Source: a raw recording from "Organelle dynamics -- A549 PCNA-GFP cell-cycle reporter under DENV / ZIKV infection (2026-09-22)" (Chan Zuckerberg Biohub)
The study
Live A549 human lung adenocarcinoma cells, endogenously tagged with PCNA-GFP and seeded at 70,000 per well, were left uninfected or infected with Dengue or Zika virus at MOI 5 and imaged in 3D on the mantis label-free and light-sheet microscope.

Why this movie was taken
It is one of 28 fields of the uninfected well, for comparison with one Dengue and one Zika well; nobody chose it for what it shows. Left panel: PCNA-GFP fluorescence (white), a reporter of DNA replication foci in S phase. Right panel: label-free phase of the same field, one plane. There are 91 frames, 30 min apart, from 3 h to 48 h after the other wells were infected; this well received no virus. Scale 0.227 µm per pixel; no printed clock or scale bar. The fluorescence is a projection that may miss part of the cells' depth, reduced in size and shown at gamma 0.55 with fixed contrast, so the brightest parts can saturate. Bleaching, drift and focus are uncorrected. Fields of one well can overlap and are not independent replicates. Nucleus and membrane predictions are not shown.

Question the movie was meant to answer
Without infection, how do the PCNA signal, its pattern within cells, and the cells' number and shape behave over the recording?

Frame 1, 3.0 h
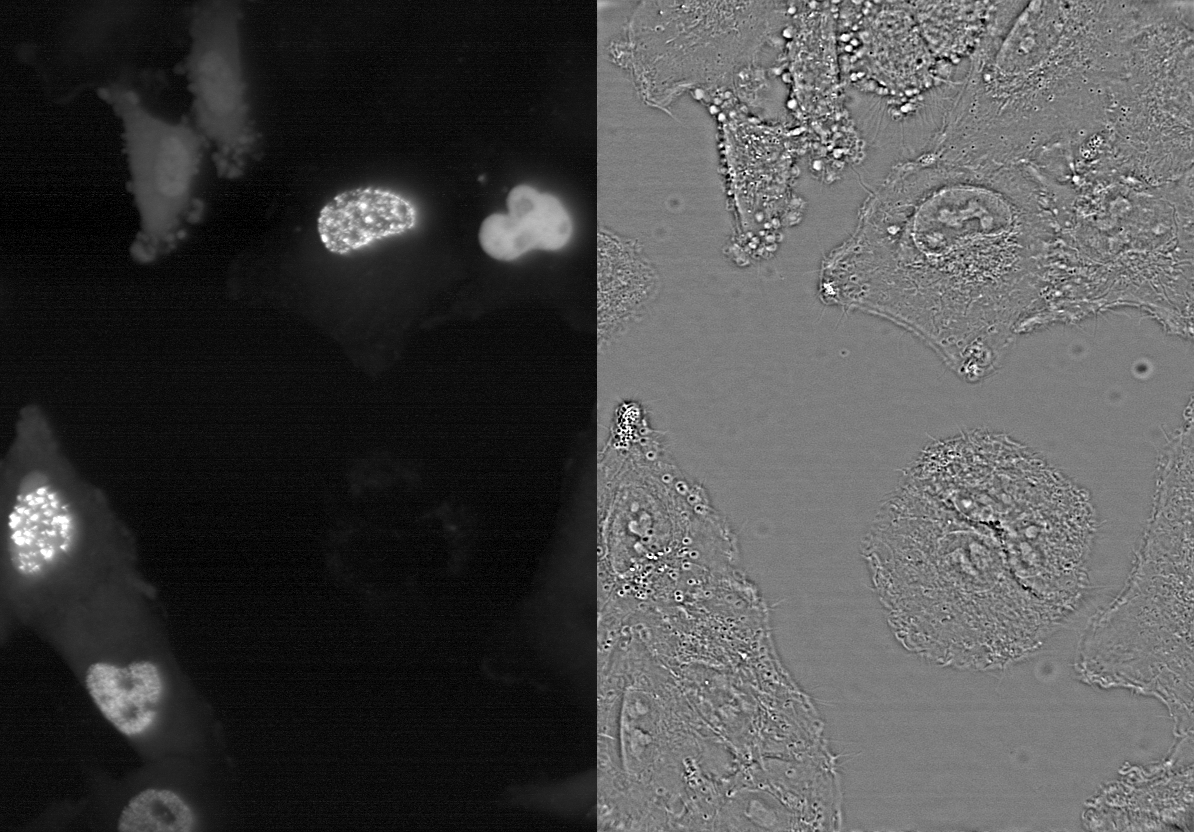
These A549 lung adenocarcinoma cells carry GFP on their own PCNA, the ring-shaped clamp that encircles DNA and holds polymerases on the template. From other work, PCNA is spread smoothly through the nucleus outside S phase. It gathers into fine foci in early S, moves to the nuclear and nucleolar rims in mid S, and forms fewer, larger foci in late S as heterochromatin replicates. With no virus added, the well shows how this cycle, cell number and cell shape behave on their own over 45 h.

The population is unsynchronised. One left-hand nucleus is packed with large bright clusters, suggesting late S, while the upper-central nucleus has separate bright foci along its edge and inside, suggesting mid to late S. The heart-shaped nucleus below is finely grained, probably earlier in S. A lobed nucleus holds smooth PCNA that spares its nucleoli, so it is probably in a gap phase, likely G2 given its brightness.

Two narrow, blebbing cells near the top have PCNA throughout their bodies; they may be respreading after division or be stressed or dying. The isolated, spread central patch is three adjoining cells with almost no PCNA signal, so they may be quiescent or poorly tagged. Open substrate leaves most cells room to spread.

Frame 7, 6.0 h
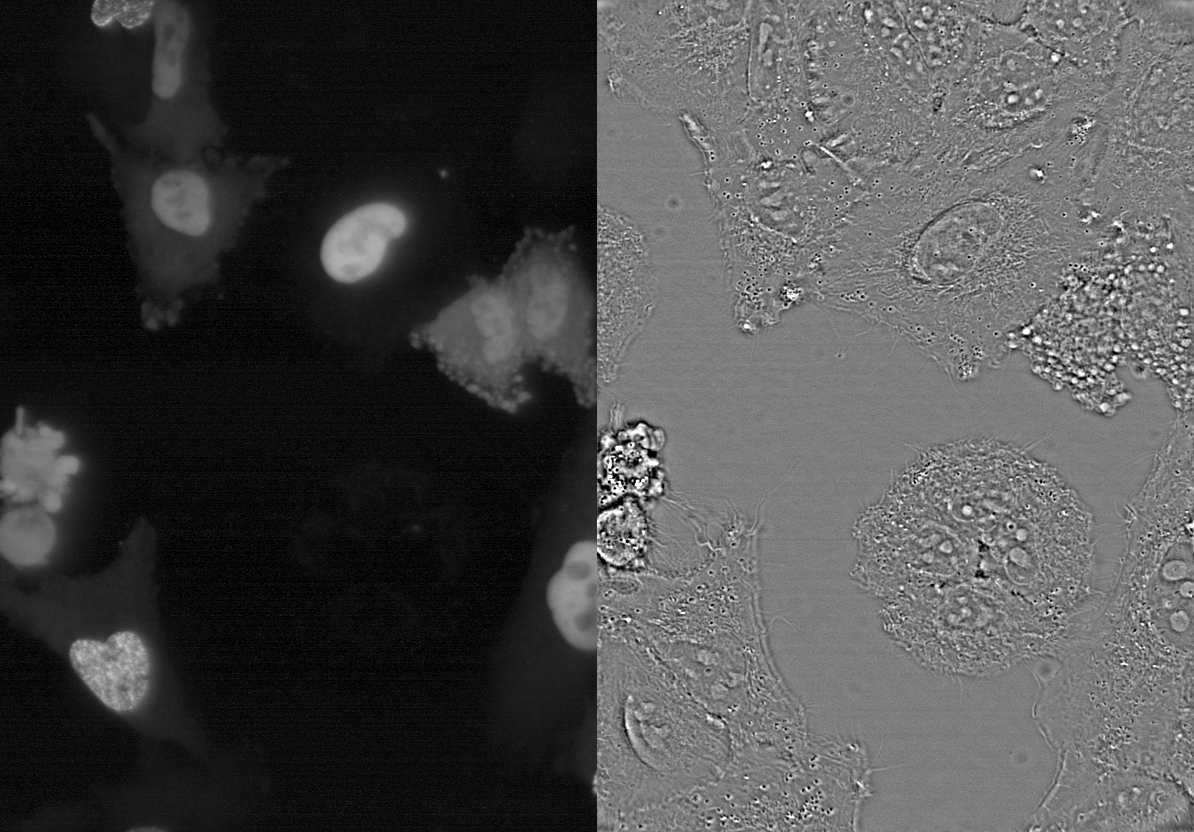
The cycle runs briskly here: one cell finishes S phase and others divide. The upper-central nucleus concentrates its PCNA into fewer, larger foci by 4.0 h. It loses nearly all of them by 4.5 h and is smooth by 5.5 h, so clamps are being unloaded as the last heterochromatin is copied and G2 begins.

The lobed nucleus was indeed in G2. Its cell rounds up at 5.0 h with PCNA spread throughout, meaning the nuclear envelope has broken down, and a faint darker bar is probably the chromosome plate. By 5.5 h there are two blebbing daughters, which flatten and re-import PCNA by 6.0 h. The left late-S nucleus turns smooth by 4.0 h; its cell rounds at 5.5 h and is probably dividing now, an unusually short G2.

The narrow blebbing cells likewise respread with nuclear PCNA, favouring recent division over dying. In the PCNA-dim island one of the three cells divides at 4.0 h, its daughters joined at a furrow and ringed by retraction fibres; by 5.0 h both have flattened, making four cells. They are therefore poorly tagged rather than quiescent. The heart-shaped nucleus is still replicating.

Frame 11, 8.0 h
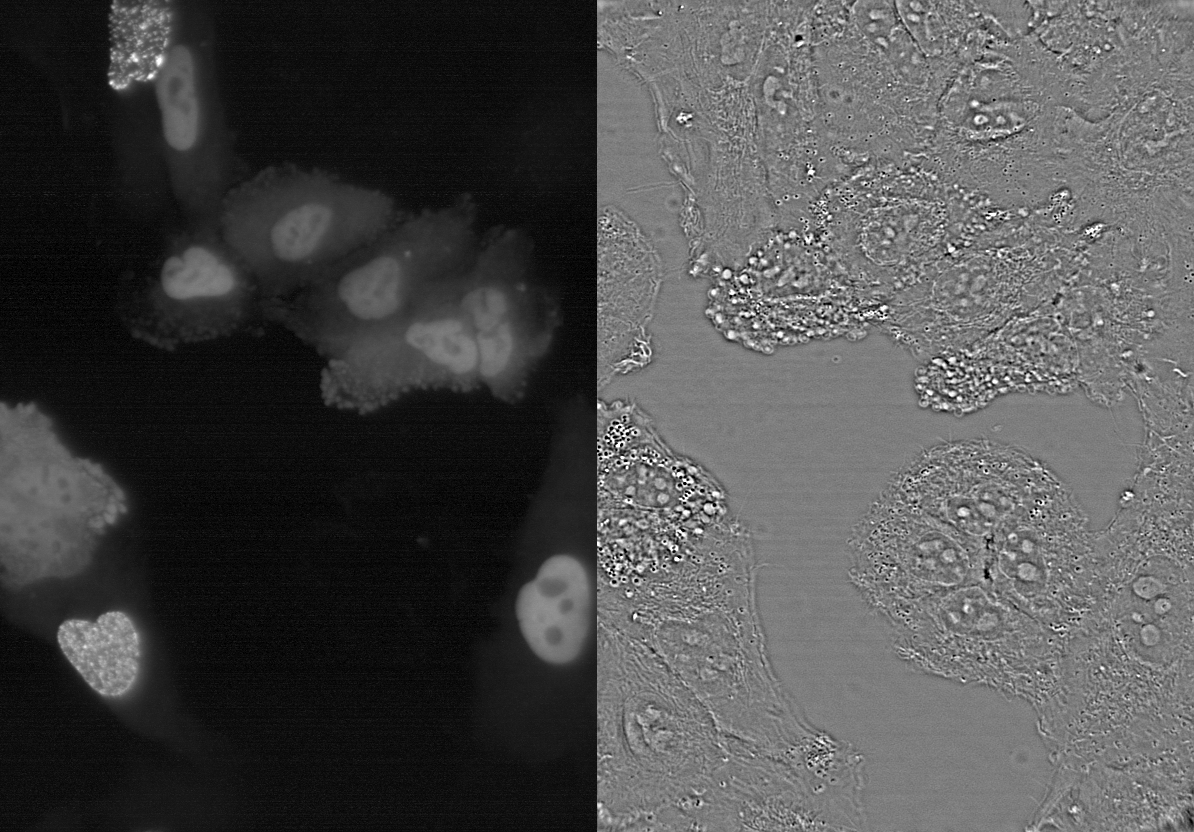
The upper-central cell completes the sequence from S phase through G2 to division. It is rounded by 6.5 h, held by a halo of retraction fibres, with PCNA evenly spread through the cell because the nuclear envelope has broken down. Two daughters lie side by side at 7.0 h, next to the lobed cell's daughters of 5.5 h. PCNA returns to their nuclei by 7.5 h and sharpens by 8.0 h as import resumes. Its last foci had largely vanished by 4.5 h, so G2 lasted only about 2 h, making the left cell's short G2 less exceptional. The daughter nuclei are much dimmer than their mother's, as expected when the PCNA pool is halved and partly cytoplasmic.

The left dividing cell has flattened, but PCNA still fills its cytoplasm at 8.0 h, a slower recovery; whether it separated cleanly is unclear.

The heart-shaped nucleus is still replicating, and a nucleus entering at the top has large rim foci, suggesting mid to late S. The PCNA-dim island keeps its four nuclei, with no new division seen there.

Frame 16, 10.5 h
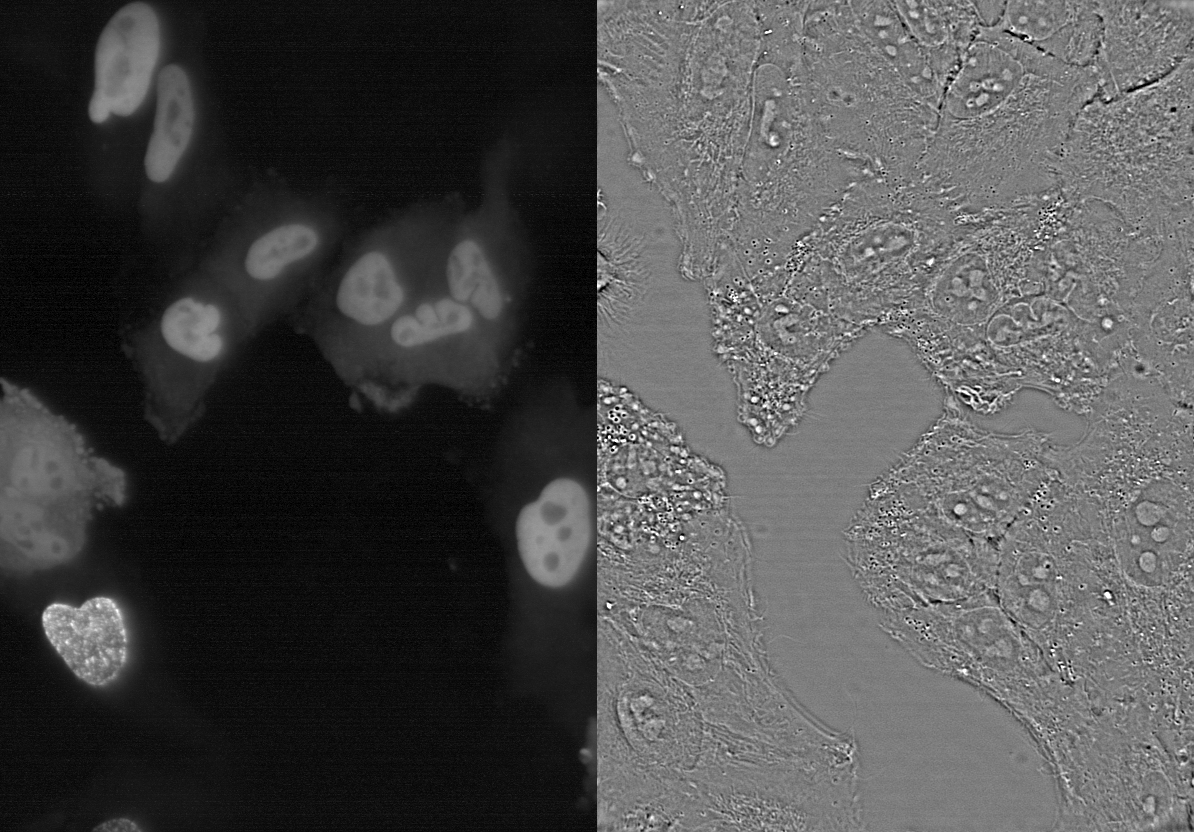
One cell finishes DNA replication while the recent daughters settle into G1. The nucleus that entered at the top keeps large PCNA foci until 9.0 h, retains only a few at 9.5 h and is smooth by 10.0 h. Its clamps were therefore unloaded within about an hour as the last domains were copied, and it is now in G2. The heart-shaped nucleus is still in S, but its fine grain has coarsened into larger patches, consistent with later-replicating domains.

The daughter cells lose most of their blebs, and smooth nuclear PCNA stands out more clearly against the cytoplasm. They spread; one extends toward open substrate, and two nuclei become notched or lobed, perhaps under cytoskeletal load. The left cell remains abnormal: 5 h after rounding, PCNA still fills its cytoplasm and its nuclei are only faintly brighter, suggesting impaired import or stress.

PCNA-dim cells at the top-right and left edges retract, leaving radiating fibres, probably rounding for mitosis. The dim island spreads upward and meets its neighbours.

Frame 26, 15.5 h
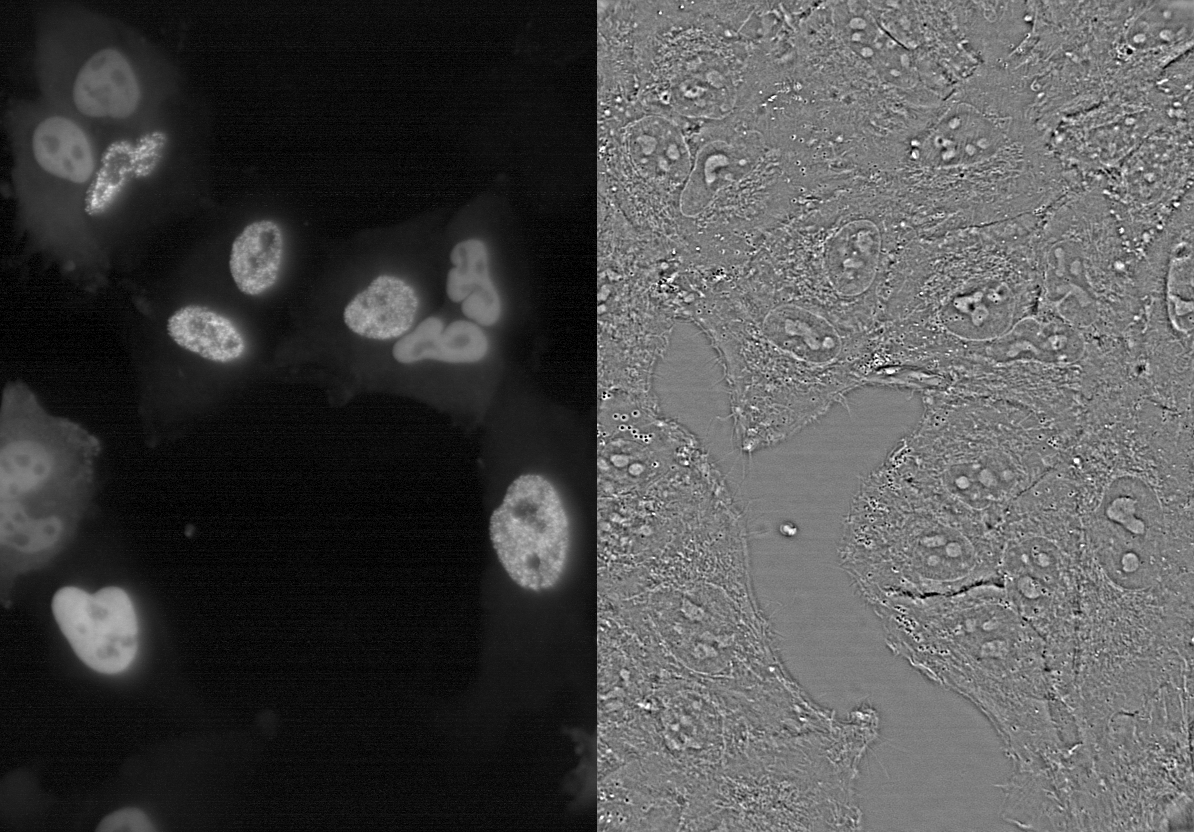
Several cells pass from G1 into S phase, apparently abruptly. Smooth PCNA gives way to foci in two central nuclei and the right-edge nucleus between 11.0 and 11.5 h, in the lower of the left-central pair by 13.5 h, and in the elongated top nucleus by 15.5 h. This probably reflects clamp loading as many origins fire. The two central nuclei are the upper-central cell's daughters, born at 7.0 h, so their G1 lasted only about 4.5 h and sisters entered together. Their coarse first foci then spread more evenly as more chromatin replicates. The two notched nuclei, the lobed cell's daughters born at 5.5 h, are older yet stay smooth, so entry varies between families.

The heart-shaped nucleus finishes: its patches merge into large clusters by 14.0 h, few remain at 14.5 h, and it is smooth by 15.0 h. Its S phase exceeded 11 h. The top G2 cell rounds at 13.0 h and has two daughters by 14.0 h, after about 3 h in G2. The PCNA-dim top-right cell divides by 11.5 h; another at lower left rounds at 14.0 h and reflattens.

The abnormal left cell's nuclei now stand out better, favouring slow recovery over failed import. Spreading cells narrow the open substrate.

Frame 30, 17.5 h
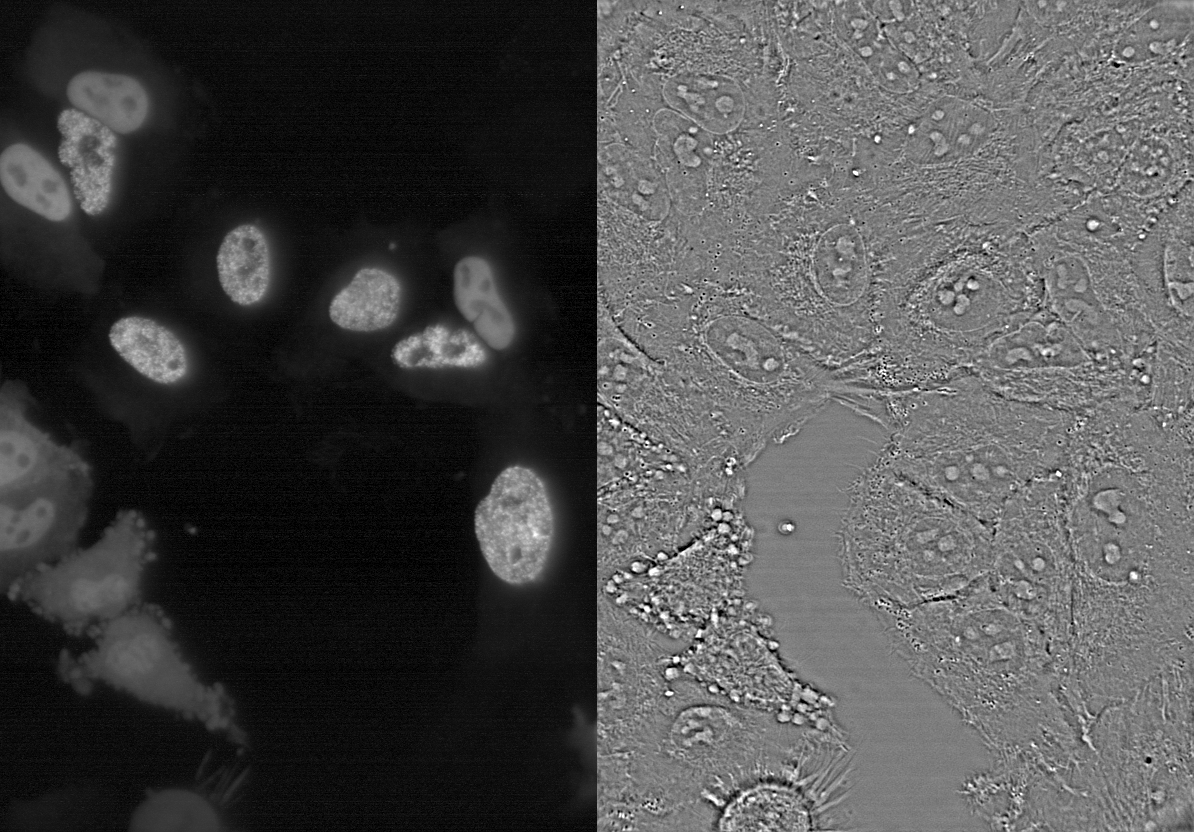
The heart-shaped cell goes from G2 through division in about an hour. At 16.0 h its smooth PCNA still spares the nucleoli. By 16.5 h those gaps have nearly vanished while PCNA stays nuclear, suggesting that the nucleoli are dissolving in prophase. At 17.0 h the cell is round with PCNA throughout, so the envelope has broken down, and a darker bar marks the likely chromosome plate. Two blebbing daughters are spreading by 17.5 h, with PCNA only slightly concentrated in their centres as import begins. From last foci to rounding took about 2 h, another short G2. A second, smooth-nucleus cell at the lower edge is rounded by 17.5 h, held by retraction fibres.

The lower notched nucleus enters S phase between 16.0 and 16.5 h with coarse, bright foci; its notched neighbour stays smooth. The elongated top nucleus fills more evenly with foci.

PCNA still fills the abnormal left cell's cytoplasm 12 h after rounding, so its recovery remains incomplete. Spreading cells close the narrow upper-left arm of open substrate.

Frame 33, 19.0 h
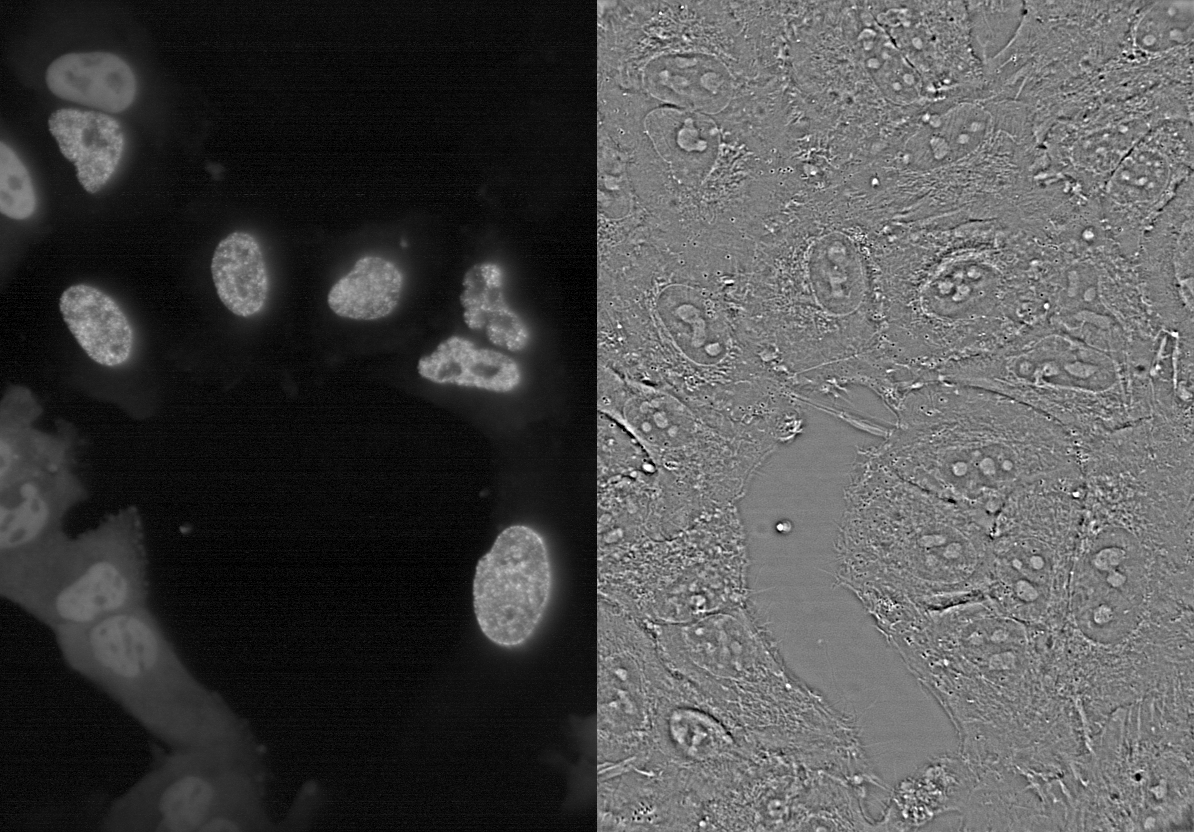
The upper notched nucleus fires its origins as S phase starts: its PCNA is smooth at 18.5 h and gathered into coarse, uneven foci by 19.0 h. Its notched sister entered about 2.5 h earlier and now fills more evenly with foci. Both were born from the lobed cell at about 5.5 h, so they spent roughly 11 and 13.5 h in G1, against about 4.5 h in the neighbouring central sisters. Birth at the same time does not fix the time of entry, and G1 differs even more between families. The right-edge nucleus, in S since 11.5 h, gains a PCNA-lined rim, suggesting that peripheral chromatin is now replicating in mid S.

The heart-shaped cell's daughters lose most blebs, spread and elongate. Their nuclei stand out with nucleoli re-formed by 18.5 h, while some PCNA remains in the cytoplasm. The rounded lower-edge cell blebs and flattens by 18.0 h and probably divided; a nucleus is visible again, with perhaps a second at the edge.

PCNA persists in the abnormal left cell's cytoplasm. Spreading cells narrow the lower end of the open substrate.

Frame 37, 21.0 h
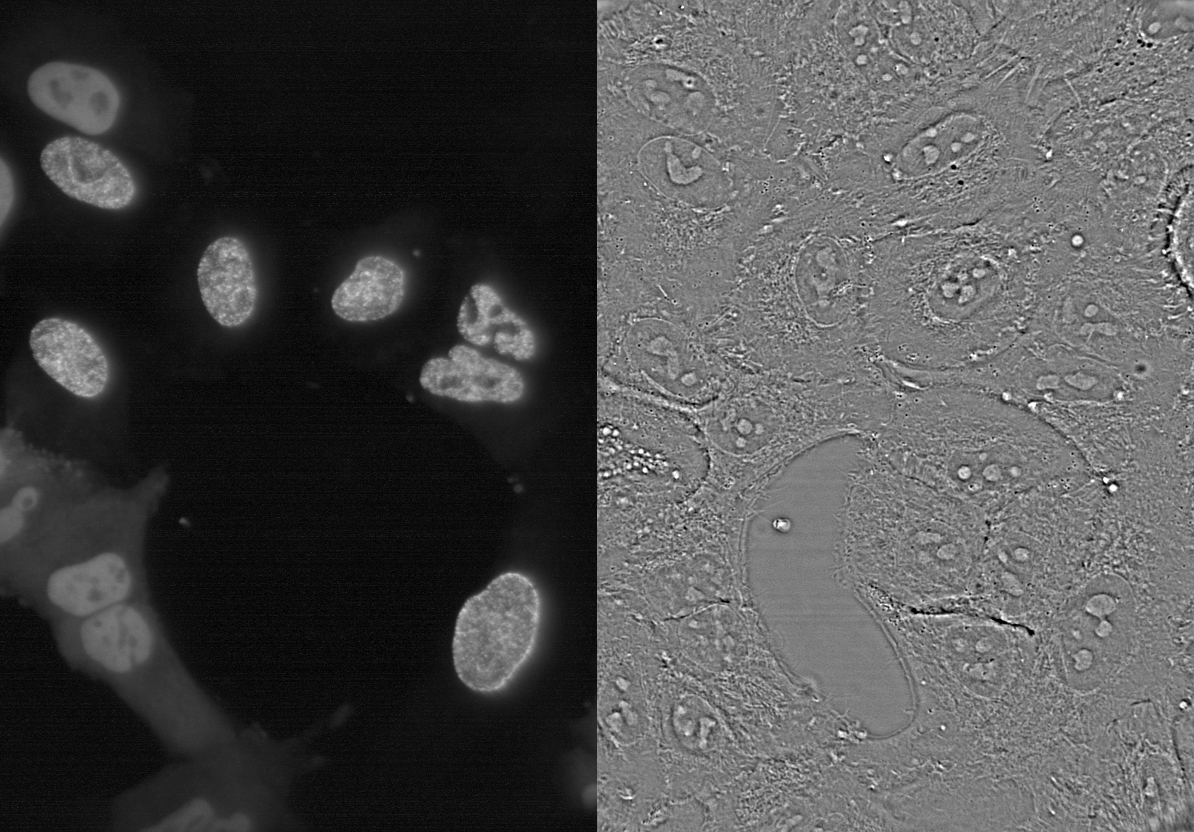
Replication moves into chromatin at the nuclear and nucleolar borders. The elongated top nucleus, in S since about 15.5 h, rounds out, and by 20.5–21.0 h PCNA outlines its large nucleolus. The right-edge nucleus keeps a PCNA-lined rim, supporting mid S there. Foci fill the left-central nucleus more evenly, while the two notched nuclei remain coarsely patched. No tagged nucleus visibly finishes or enters S, and the smooth topmost nucleus has yet to commit.

The heart-shaped cell's daughters still hold PCNA in their cytoplasm 3.5 h after division, so nuclear recovery is gradual even after a normal mitosis. The abnormal left cell remains PCNA-filled and irregular.

A PCNA-dim cell at the upper right rounds up by 21.0 h, probably for mitosis. At the left edge, a cell thickens and shows bright granules, possibly vesicles or droplets; division or stress could explain it. Neighbours seal both ends of the open substrate, leaving a smooth-edged crescent, perhaps under actomyosin tension.

